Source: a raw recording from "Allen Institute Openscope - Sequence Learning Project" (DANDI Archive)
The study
Head-fixed mice on a running wheel passively watch three 2 s greyscale natural movie clips (A, B, C) while two-photon microscopy images four visual cortical areas at two depths each. Random-order sessions come before and after training on the fixed sequence A-B-C. The study asks whether cortical neurons come to predict a learned sequence, and whether this is common to several areas.

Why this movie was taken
It is one of many recordings, an unselected excerpt of a random-order session (clips and grey screen) with 5 earlier training sessions on record, 19 min in. Awake female mouse 703102, 148 days old, Cux2-CreERT2;Camk2a-tTA;Ai93(TITL-GCaMP6f); posteromedial visual cortex (PM), 263 µm deep, one plane. GCaMP6f in upper-layer excitatory neurons brightens when a cell fires. Left: fluorescence, fixed contrast. Right: same field as dF/F against each pixel's median in this clip, black 0% to white +41%; flickering speckle is noise. 142 frames, 0-59.32 s, about 0.42 s apart, each averaging 4 raw frames; motion-corrected, smoothed; 1.21 µm pixels. Onsets (s): grey -1.3, 4.8, 10.8, 14.8, 16.8, 22.8, 28.8, 32.8, 38.8, 40.8; A 12.8, 20.8, 36.8, 48.8, 52.8; B 6.8, 8.8, 18.8, 42.8, 44.8, 50.8, 56.8, 58.8; C 0.7, 2.7, 24.8, 26.8, 30.8, 34.8, 46.8, 54.8. Running speed about 0.

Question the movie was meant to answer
Does fluorescence of cells in this field change over the minute, and is any change related to which clip or grey screen is shown?

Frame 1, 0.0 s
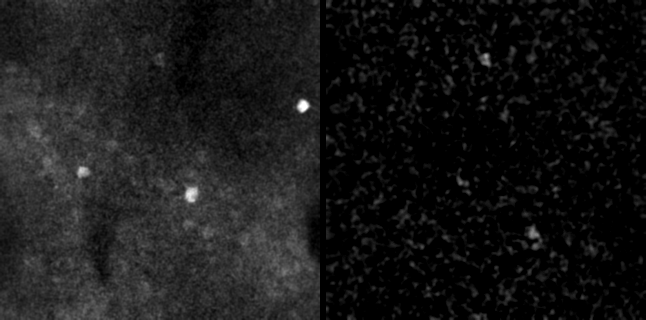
This field holds layer 2/3 excitatory neurons of area PM, a higher visual area that receives much of its input from primary visual cortex. When such a neuron spikes, calcium enters through voltage-gated channels and binds GCaMP6f. The fluorescence rises within tens to hundreds of milliseconds and fades over several hundred more, so each averaged frame reports recent spiking rather than single spikes. The movie tests whether these cells respond selectively to A, B, C or grey, here in random order after sequence training, in a stationary mouse.

The animal is now about 1.3 s into a grey screen, and the population is mostly quiet. Three somata stand out in raw fluorescence but show no clear rise above their own medians, so their brightness is a standing level, probably from strong indicator expression or persistently high calcium rather than a current burst. Modest dF/F elevations instead mark a dim soma in the upper field, another below and beside the brightest central cell, and a weaker patch left of that cell. These could be sparse spontaneous firing, a response to the grey onset, or calcium decaying from earlier activity; one frame cannot separate them. Dark gaps in the diffuse neuropil glow are probably blood vessels, which contain no indicator or shadow the tissue beneath.

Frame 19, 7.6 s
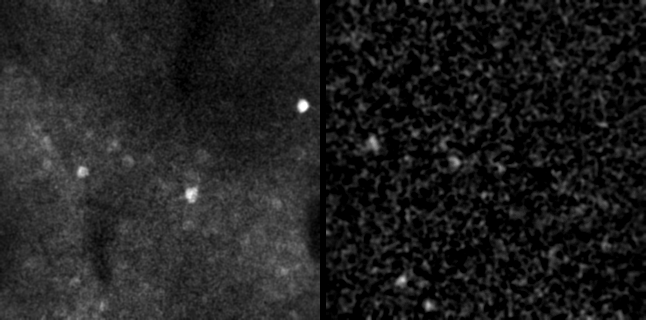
PM's layer 2/3 is firing sparsely, with different small groups of neurons active from moment to moment. As the first C began, a neuron to the lower right of the brightest central cell flashed strongly for about one frame, probably too early to be driven by C. About 0.6 s into C, two neurons beside the central cell rose together; one stayed elevated to the clip's end and had faded 1.1 s into the repeat. Late in the repeat, a right-edge neuron below the bright right soma and then a lower-edge neuron each brightened within one frame and dropped within the next, as brief bursts should. Neither fired late in the first C, so any response to C was brief or variable.

At the return to grey, a neuron at the lower-right field edge became one of the strongest so far and stayed high about 1.5 s in, joined by a cell on the left flank. Grey therefore does not silence this population; spontaneous firing or an offset response could explain it. Now, 0.8 s into B, the left cell has dimmed as its calcium clears, while a central soma and two lower ones are modestly elevated.

The background is also slightly higher now and was early in the first C, possibly reflecting visually driven neuropil input, though a field-wide brightness shift could look similar. Single presentations cannot establish clip selectivity.

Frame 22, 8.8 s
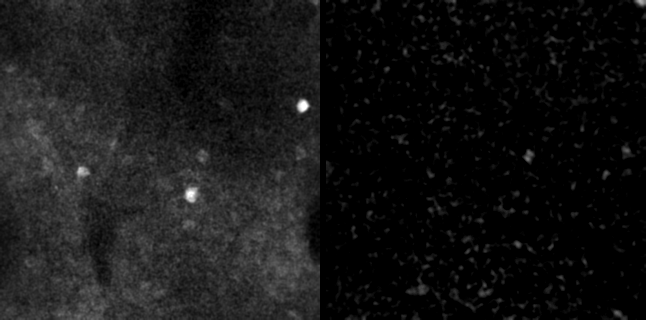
PM's upper-layer neurons hand activity from one small group to another as B runs, as expected if different cells fire at different moments of the clip, though spontaneous firing would look similar. The left-flank, central and two lower neurons active 0.8 s into B had largely faded 0.4 s later, fast enough to suggest brief firing followed by GCaMP6f decay. A cell at the lower-right edge then rose strongly and began to dim. About 1.6 s into B, a neuron above and right of the bright left soma and a neighbouring pair near the lower edge were elevated.

Now, as B restarts, a soma just above the brightest central cell and one near the right edge are modestly raised, with a stronger signal in the upper-right corner. It is probably too early for these to be responses to the repeat. The diffuse background fell steadily through late B, compatible with waning neuropil input, though a field-wide brightness or focus shift remains possible.

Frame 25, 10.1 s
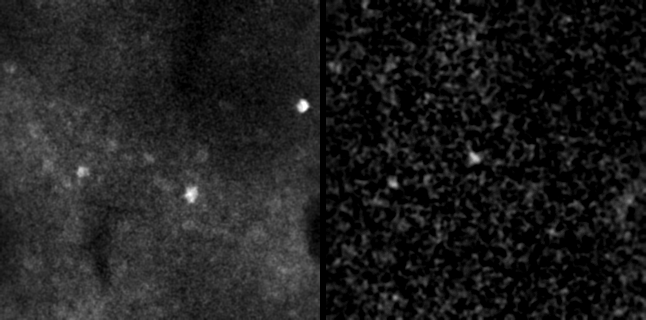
Two PM neurons fired, probably in brief bursts, about 1.3 s into the repeat of B. One lies up and left of the brightest central cell and rose from background within one frame, about 0.4 s. The other, just below and left of the bright left soma, may have been faintly raised earlier in the clip before brightening clearly. The fast rise of the first fits calcium entering during spikes; whether B drove it or it was spontaneous cannot be told from one presentation.

The soma above the central cell and the upper-right corner signal lost their elevation within about 0.4 s of the restart, so those signals were not sustained through the repeat.

Diffuse fluorescence rose again by 0.5 s into B, then stayed raised. Recurrence early in a clip favours visually driven axons and dendrites in the neuropil, although the near-uniform rise could also reflect monitor light or a focus shift.

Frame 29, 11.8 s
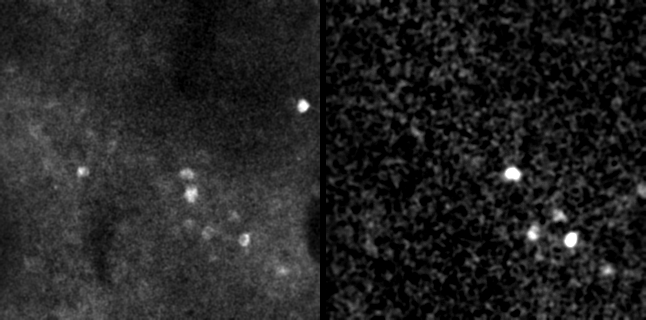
About 1 s into grey, several PM neurons fire nearly together, the strongest joint event so far. The soma above the brightest central cell was only faintly raised at 11.4 s, then brightened sharply within 0.4 s. A neuron to the lower right rose just as strongly, joined by two weaker cells between them, one farther toward the lower-right edge and one at the right edge. The lower-right cell is ring-shaped, as expected when cytosolic GCaMP6f is largely excluded from the nucleus.

Diffuse fluorescence jumps with them to its highest level so far although the screen is unchanged, so the surrounding neuropil probably shares the event. This group was quiet just after grey began. A direct offset response usually starts within a few hundred milliseconds, so the delay probably favours a spontaneous, recurrently driven burst or a brief arousal shift. Different cells stood out in the previous grey, which also argues against a fixed grey response.

The two neurons active at 10.1 s had mostly faded by 10.5 s. Diffuse fluorescence also fell then, before B ended, so its elevation did not last through the clip.

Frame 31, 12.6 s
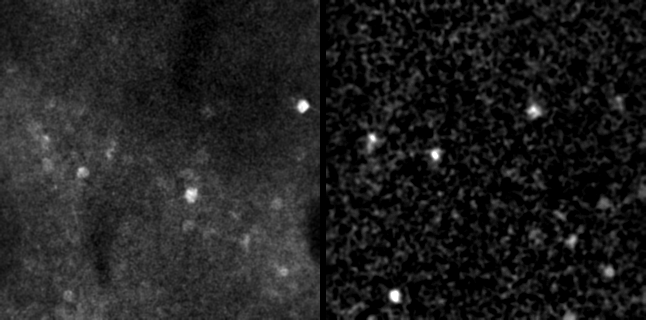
PM's joint grey-screen event dies away and a second, mostly different set of neurons takes over. The soma above the brightest central cell dimmed by 12.2 s and is now near baseline, and its partners to the lower right have faded to weak remnants. This stepwise loss fits a brief burst, then calcium clearance and GCaMP6f decay, rather than sustained firing.

A neuron near the lower-left edge was faintly raised at 12.2 s and is now strong. Three others, one on the left flank, one above and right of the bright left soma and one in the upper field, brightened within the last frame. The left-flank cell sits where a neuron fired late in the previous grey, so late-grey firing has recurred in one cell. The second lies about 13 µm from the cell raised late in the first B and is probably its neighbour, so it says nothing yet about selectivity.

Clip A starts at 12.8 s, too late to explain most of this signal. Ongoing recurrent activity is likelier; anticipation of A cannot be judged from one transition in a random-order session.

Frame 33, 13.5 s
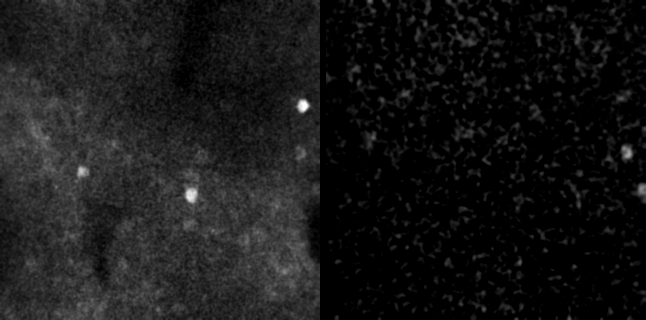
PM's grey-screen activity largely ends as clip A begins. The lower-left neuron and the upper-field cell dropped sharply by 13.0 s, and the left-flank cell dimmed more gradually, as expected once firing stops and calcium clears. The neuron above and right of the bright left soma stayed strong 0.2 s into A, then lost its signal by 13.5 s. Because it was already active before A, the clip did not start its firing.

Now, 0.7 s into A, two cells at the right edge are moderately raised. The upper one lies below the bright right soma, where a neuron fired late in the second C; it could be responding to A, but is then not exclusive to it. The lower was already faintly elevated.

Diffuse fluorescence fell soon after A began, unlike its early rises in C and B, so a neuropil increase is not a consistent clip-onset response. A may drive less input or evoke inhibition here, or simply follow a bright moment in grey. The bright reference somata and the vessel shadows keep their usual contrast, so nothing points to a focus shift.

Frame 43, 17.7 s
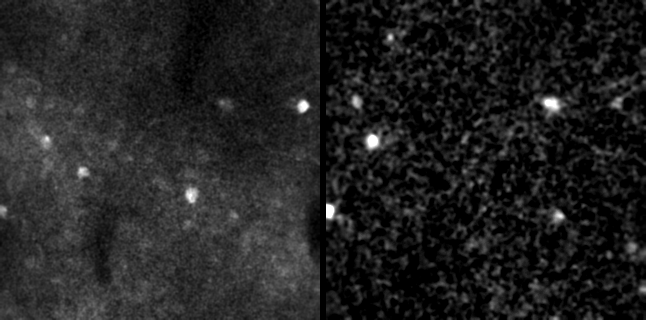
PM's upper layer moves from weak firing late in A to strong activity in grey. One right-edge neuron stayed raised to 14.3 s but was quiet by 14.7 s, so any response to A was temporary. A cell just above and right of the bright left soma rose at 14.7 s, in the last moments of A, and was gone within about 0.4 s; it is a different cell from the one active just before A.

A left-edge neuron has been active since about 0.3 s into the first grey. A left-flank neuron, which also fired late in two previous greys, was recruited by 16.4 s, brightened further by 16.8 s and remains strong; both probably spike repeatedly rather than in one brief burst. A ring-shaped neighbour above the left-flank cell and an upper-left cell have dimmed, while cells left of the brightest right soma and lower right of the central soma are now strong. Spontaneous recurrent activity probably drives this, since the screen stayed grey.

Diffuse fluorescence also rises during unchanged grey, as it did at 11.8 s, so clip input is not its only source; an internal-state change is possible. A spot at the edge of the bright right soma could be residual motion or a neighbouring cell.

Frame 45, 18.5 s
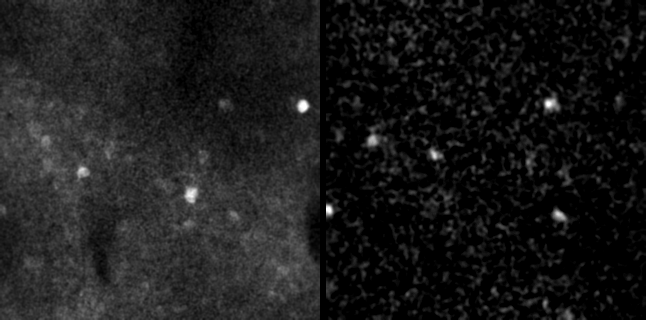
PM's grey-screen activity winds down, with one further neuron joining late, 3.7 s into continuous grey and just before B. The left-flank neuron and the cell left of the brightest right soma stayed strong through 18.1 s, then dimmed clearly by 18.5 s. Their high phase followed by decline suggests spiking continued before stopping or slowing, after which calcium cleared. The ring-shaped neighbour and the upper-left cell had largely faded by 18.1 s, so the group does not switch off together. The left-edge cell is dimming but still strong, while the cell lower right of the central soma peaked at 18.1 s and is still raised.

A soma above and right of the bright left soma went from faint to moderate. It matches the neuron that fired at the end of the grey before A, so its firing has come late in grey both times. With the next clip unpredictable here, spontaneous firing is the simplest explanation.

Diffuse fluorescence also falls without a screen change, so part of its variation does not follow the stimulus. A brief spot beside the bright right soma could be motion or a neighbouring cell.

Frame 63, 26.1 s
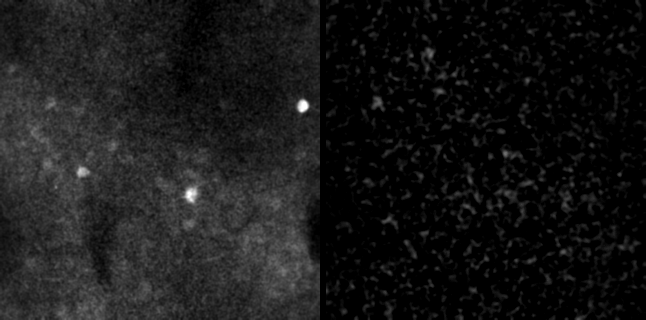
PM's layer 2/3 moves from its grey-screen burst to a series of brief firings in B, A, grey and C, then near silence. About 1 s into B, an upper-left edge neuron had risen sharply while most grey-active cells faded; the one lower right of the central soma stayed strong to 1.4 s. The edge neuron had cleared by early A, fitting a burst followed by calcium removal and GCaMP6f decay. A neuron up and left of the central soma peaked 1.8 s into B and was fading 0.2 s into A; a cell there also fired late in an earlier B, so a late-B response is possible.

About 1.1 s into A, the right-edge neuron below the bright right soma fired strongly with a neighbour nearer the centre. The same edge cell rose in the first A, but also in C, so it may respond to A without being exclusive to it. The cell just above the bright left soma rose faintly as A ended, as at 14.7 s.

Grey began quietly, but that right-side neighbour fired again late in it and faded in early C. An upper-left neuron then rose 0.4-0.9 s into C. At 1.3 s only weak signals remain. Diffuse signal was high in B and low in A, as before.

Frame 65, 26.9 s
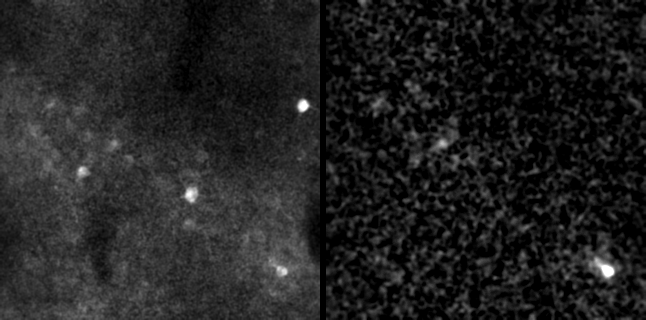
A single neuron in lower-right PM breaks the near-silence with a strong burst late in clip C. At background level 1.3 s into the clip, it rose within 0.4 s and was brighter still 0.1 s into the repeat of C. The rise began before the restart, so the new onset did not start it. The continued climb suggests further spikes added calcium, although GCaMP6f's rise time and frame averaging may contribute. A fainter elongated signal runs up and left from the soma; a signal at that spot rose alone about 1 s into the first C, so a second active cell touching it is likelier than a filling dendrite. Late-C image content could drive the burst, but so could spontaneous firing: the same soma was active in grey at 11.8-12.6 s.

A soma above and right of the bright left soma is moderately raised. It matches the cell raised late in the first B rather than the one that fired at the ends of two greys. Diffuse signal has jumped to one of its highest levels; since this frame averages roughly the first half second of the repeat, an early neuropil response to C is possible.

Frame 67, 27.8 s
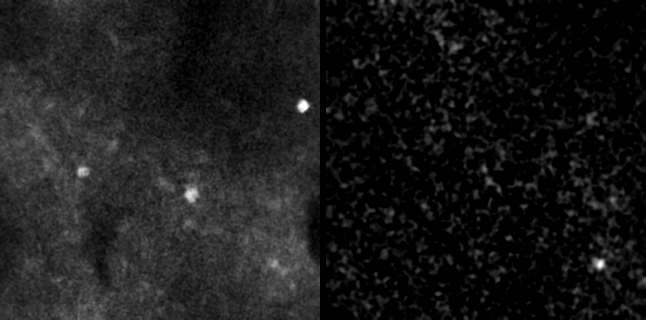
Activity in lower-right PM passes from one neuron to its immediate neighbour during the repeat of C. The cell that burst late in the first C fell sharply by 0.5 s into the repeat and is near background at 1.0 s, as expected if spiking stopped and calcium cleared. The fainter signal touching it persisted, then strengthened into a compact, soma-like spot about 13 µm away while the first cell faded. The bright reference somata stayed in place, so this is not tissue motion but a second neuron.

Adjacent cells can share input, but this staggered firing could also be spontaneous. The second cell was already faintly active near the clip boundary. It also rose about 1 s into the very first C but not in the two other Cs so far, so any C response is unreliable.

Two small signals below and left of the central soma appeared at 27.3 s and vanished by 27.8 s, possibly brief firing. The soma above and right of the bright left soma also lost its elevation. Diffuse fluorescence was high in the first half second of C and then fell, repeating the course seen in the first C, so a transient neuropil response early in C is supported.

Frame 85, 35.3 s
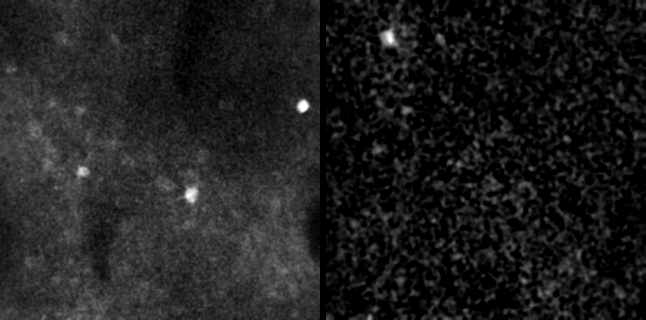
PM's upper layer passes activity from a persistent lower-right neuron to the upper-left field over two greys and two Cs. The first of the lower-right pair is strong again by the end of C and through most of grey, probably through continued spiking, is weak early in the next C, then moderately raised as C ends. Raised near three C endings, it is a candidate for a late-C response, though its grey firing rules out exclusivity. A cell just below it fires in both greys.

A ring-shaped neuron below and left of the bright right soma is strong 0.2 s into grey and fades steadily over the next 1.3 s, fitting late-C or offset firing. The upper-left neuron that rose about 0.9 s into C at 25.7 s rises again 0.8 s into C at 31.6 s; it was weakly raised in the C between, so a mid-C response is possible. Two other upper-left neurons become strong in the following grey, one of them also active in grey at 16.8 s. That one is still raised 0.5 s into the next C, which therefore did not start it.

Diffuse fluorescence rises early in both Cs, as in the earlier ones. This supports a clip-evoked neuropil contribution.

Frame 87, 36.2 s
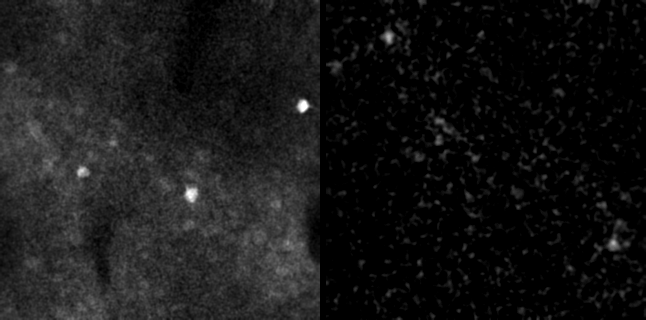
PM's layer 2/3 passes activity to a new, mostly weak group as C runs on. The upper-left neuron that was already raised before this clip stayed strong to 35.8 s and is now only moderate, as expected if its spiking slowed or stopped and calcium is clearing.

About 1.4 s into C, a neuron in the lower right, near the edge, has risen from background within one frame, with a fainter signal just above it that could be a neighbour or a process. It lies about 34 µm from the cell raised near earlier C endings, so it is a different neuron; it too rose weakly late in the first C and in the C before this one, so a late-C response is possible but variable. The soma above and right of the bright left soma was raised at 35.8 s and is still faint, probably the cell also seen late in the first B and at 26.9 s. The upper-left edge neuron has joined weakly.

Diffuse fluorescence rose early in C and then fell steadily while the clip continued, the same course as in the earlier Cs. This fits a transient neuropil response, though image brightness leaking from the monitor could contribute.

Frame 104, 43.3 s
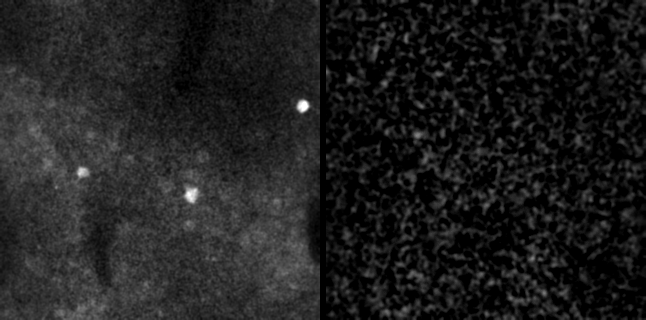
PM's layer 2/3 goes from a quiet early A through a scattered burst in mid-A to a joint burst after grey begins, then falls back to weak firing. The lower-right cells have faded by 37.4 s, 0.6 s into A. At 37.9 s several cells right of the central soma rise together, the strongest lasting one more frame. The neuron immediately above and right of the bright left soma is strong at 38.7 s, just before A ends. The same cell rose in the last frame of both earlier As, strongly then weakly, so it has now marked the end of A three times out of three. This favours a response to the end of A.

By 39.1 s it has nearly faded. At 39.5 s, 0.7 s into grey, a neuron right of the central soma, one near the lower-right edge and a lower-left pair are strong. An offset response or spontaneous recurrent burst fits; all four are near baseline by 40.8 s, consistent with brief firing and calcium clearance. Weak signals around the central soma at 42.1 s are gone 0.5 s into B.

Diffuse fluorescence drops early in A. It drifts up slightly in grey, falls back by 42.9 s, then rises within 0.5 s of B, so this rise follows the clip.

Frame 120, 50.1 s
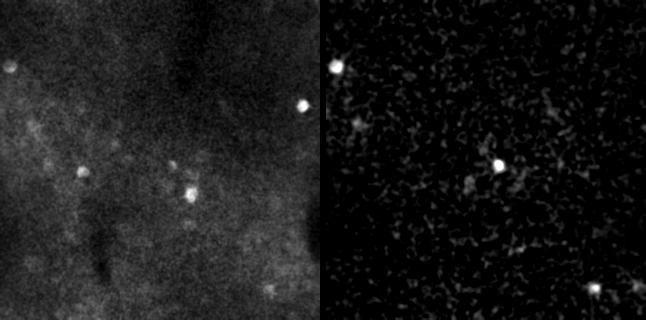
PM's layer 2/3 stays sparse through two Bs, fires briefly around the bright left soma early in C, then several separated neurons fire together during A. The first B ends almost silent. A lower-edge neuron is strong 0.6 s into the repeat but gone by 46.7 s, as expected for a brief burst followed by calcium clearance, and the upper-left edge neuron is strong about 1.5 s into it. At 47.1 s, 0.3 s into C, three neurons close around the bright left soma rise together; two have nearly gone 0.4 s later. A left-flank neuron beside that soma is raised at 48.8 s, right at the C-to-A switch and so too early to be A-driven, and has faded by 50.1 s.

Now, 1.3 s into A, the upper-left edge neuron, a soma up and left of the brightest central cell and a lower-right neuron are all strong. The first was already faintly raised before A and fired in two Bs; the second sits where a cell fired in the first C. This group did not dominate at similar times in previous As, so shared spontaneous input fits at least as well as an A response.

No strong lower-right signal appears as C ends, weakening the late-C candidate. Diffuse fluorescence rises and falls within each B and is lower in A.

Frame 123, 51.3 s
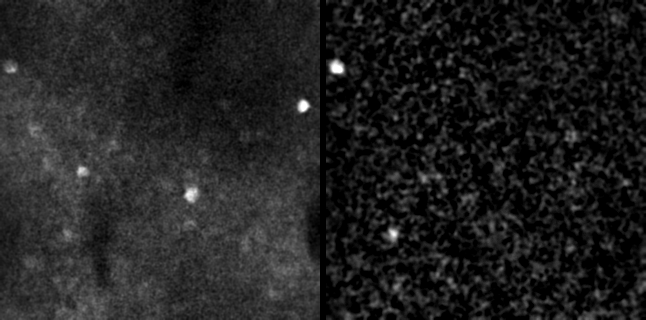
PM's A-period group breaks up one cell at a time, and the change to B does not recruit a comparable group. The lower-right neuron dims first, at 50.5 s, and is gone by 50.9 s. The soma up and left of the central cell is weak 0.1 s into B and gone by 51.3 s. The upper-left edge neuron instead climbs to a peak at 50.5 s and is still strong but declining in B, so it probably kept spiking longest. Its high phase late in A, after earlier activity in B, argues against exclusive tuning to either clip. A left-flank cell below it strengthens by 50.9 s, then nearly vanishes. The cell immediately above and right of the bright left soma is faintly raised in the last frame of A, its fourth late-A rise in four As, though the weakest to see.

A lower-left neuron rises within one frame at the A-to-B switch and dims by 51.3 s. It is probably too early to be B-driven, though frame averaging leaves a fast onset response possible.

Diffuse fluorescence rises 0.5 s into B without a preceding grey, so a grey-to-clip change is not required. B-evoked neuropil input fits, but the near-uniform rise could still be monitor light.

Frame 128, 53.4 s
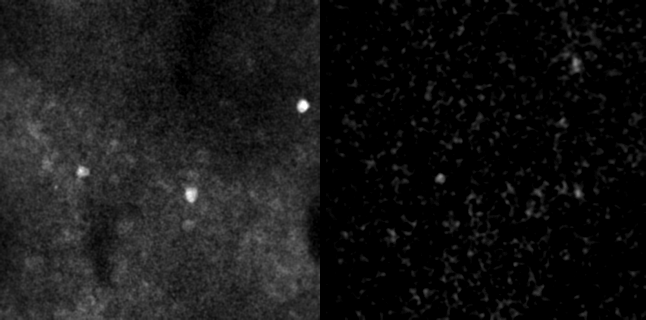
PM's layer 2/3 recruits a new scattered group late in B, then quiets abruptly as A runs. The upper-left edge neuron fades stepwise from 51.3 s and is gone by 53.0 s, fitting slowed or stopped spiking followed by calcium clearance and GCaMP6f decay. About 1.8 s into B, one neuron right of the bright left soma and another well below the central soma rise within one frame. The lower-left neuron, silent since 51.7 s, also fires again. All three precede A, so A did not start them.

A cell to the right of the central soma, raised at 52.2 s, is strong at 53.0 s after an intervening dip, suggesting separate bursts. By 53.4 s, the cell beside the left soma is only moderate and the others have largely faded. An upper-right cell is newly raised, possibly by A.

Diffuse fluorescence stays high through late B and 0.2 s into A, then falls sharply by 0.6 s. Low signal in A again makes weaker neuropil drive or inhibition more plausible, though monitor light could also explain it. B's earlier late decline does not recur.

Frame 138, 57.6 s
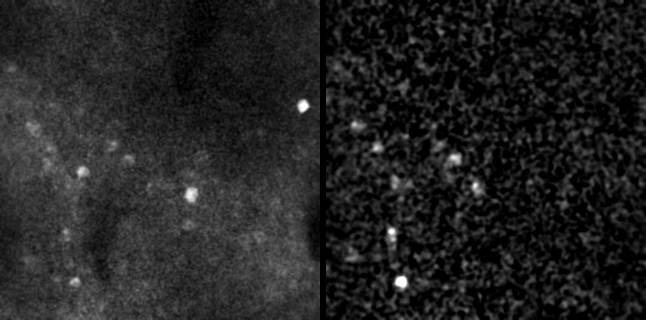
PM's layer 2/3 goes from brief bursts in late A, through a quiet early C and a short burst in mid-C, to a scattered group recruited 0.8 s into B. By 54.3 s the neuron just below the central soma is very strong; it is dimmer at 54.7 s and near baseline by 55.5 s, as calcium clears. The cell that fired late in B lay about 31 µm farther down, so this is another neuron.

The cell immediately above and right of the bright left soma rises 1.9 s into A. It has now done so at the end of all five As, and at the end of no B or grey, only more weakly late in several Cs. The rise starts before the clip ends, so it is not an offset response. This is the clearest stimulus-locked firing in the field.

A neuron up and left of the central soma fires with two lower-left cells 1.2 s into C, weakens at B's onset, then strengthens again. Now another lower-left neuron is strongest, joined by others along the left flank. These two leading cells were also raised 0.8 s into the first B, but most other Bs recruited them weakly or not at all, so any B response is unreliable. Diffuse fluorescence again rises early in B.

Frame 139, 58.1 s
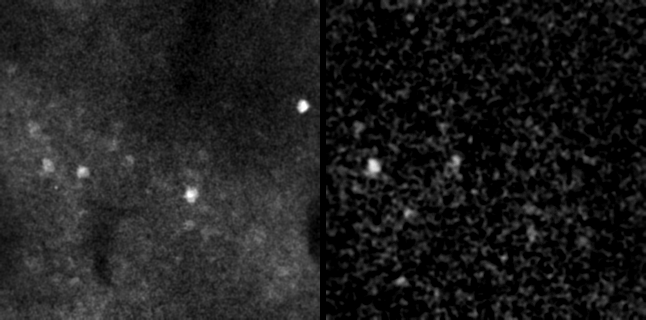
PM's layer 2/3 replaces most of its early-B group within 0.4 s, leaving one dominant left-flank neuron 1.3 s into B. That soma, just left of the bright left soma, was barely raised at 57.6 s, so its jump fits a fresh burst of spikes. The lower-left neuron, previously strongest, falls to a weak remnant, as expected when spiking stops and GCaMP6f decays. The soma up and left of the central cell dims but persists, perhaps with some continued firing. The cell immediately left of the central soma has nearly vanished, as has the elongated signal above the lower-left neuron.

This is compatible with different cells following different moments of B. But the dominant cell matches the one raised at the C-to-A switch at 48.8 s and was not strong at this moment of earlier Bs, so spontaneous turnover is at least as likely.

Diffuse fluorescence has begun to fall from its early-B peak, as in most earlier Bs. The bright somata hold their position and vessel contrast stays within its usual range, so the fading reflects the cells rather than a focus shift.

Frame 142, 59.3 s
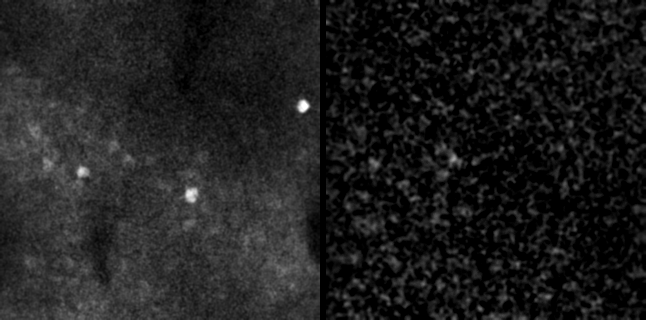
PM's upper layer falls almost silent as B ends, and the first 0.5 s of its repeat brings back only weak activity. The left-flank neuron stays strong to 58.5 s, 1.7 s into B, probably through continued spiking. It then drops close to background by 58.9 s, fitting an abrupt stop followed by calcium clearance and GCaMP6f decay. The cell up and left of the central soma has lost its signal by 58.5 s and is faintly raised again at 59.3 s, barely above noise. The recording ends before the repeat can show whether the left-flank burst recurs at the same moment in B.

Diffuse fluorescence falls late in B and rises again 0.5 s into the repeat. It has risen early in every B, so it follows the clip more dependably than nearly any soma, as reported for neuropil in mouse V1 (PMC5519560); monitor light could add to it. Most somata changed over the minute in shifting combinations across clips and grey, with no reliable selectivity. The exception is the cell immediately above and right of the bright left soma, which rose at the end of all five As.

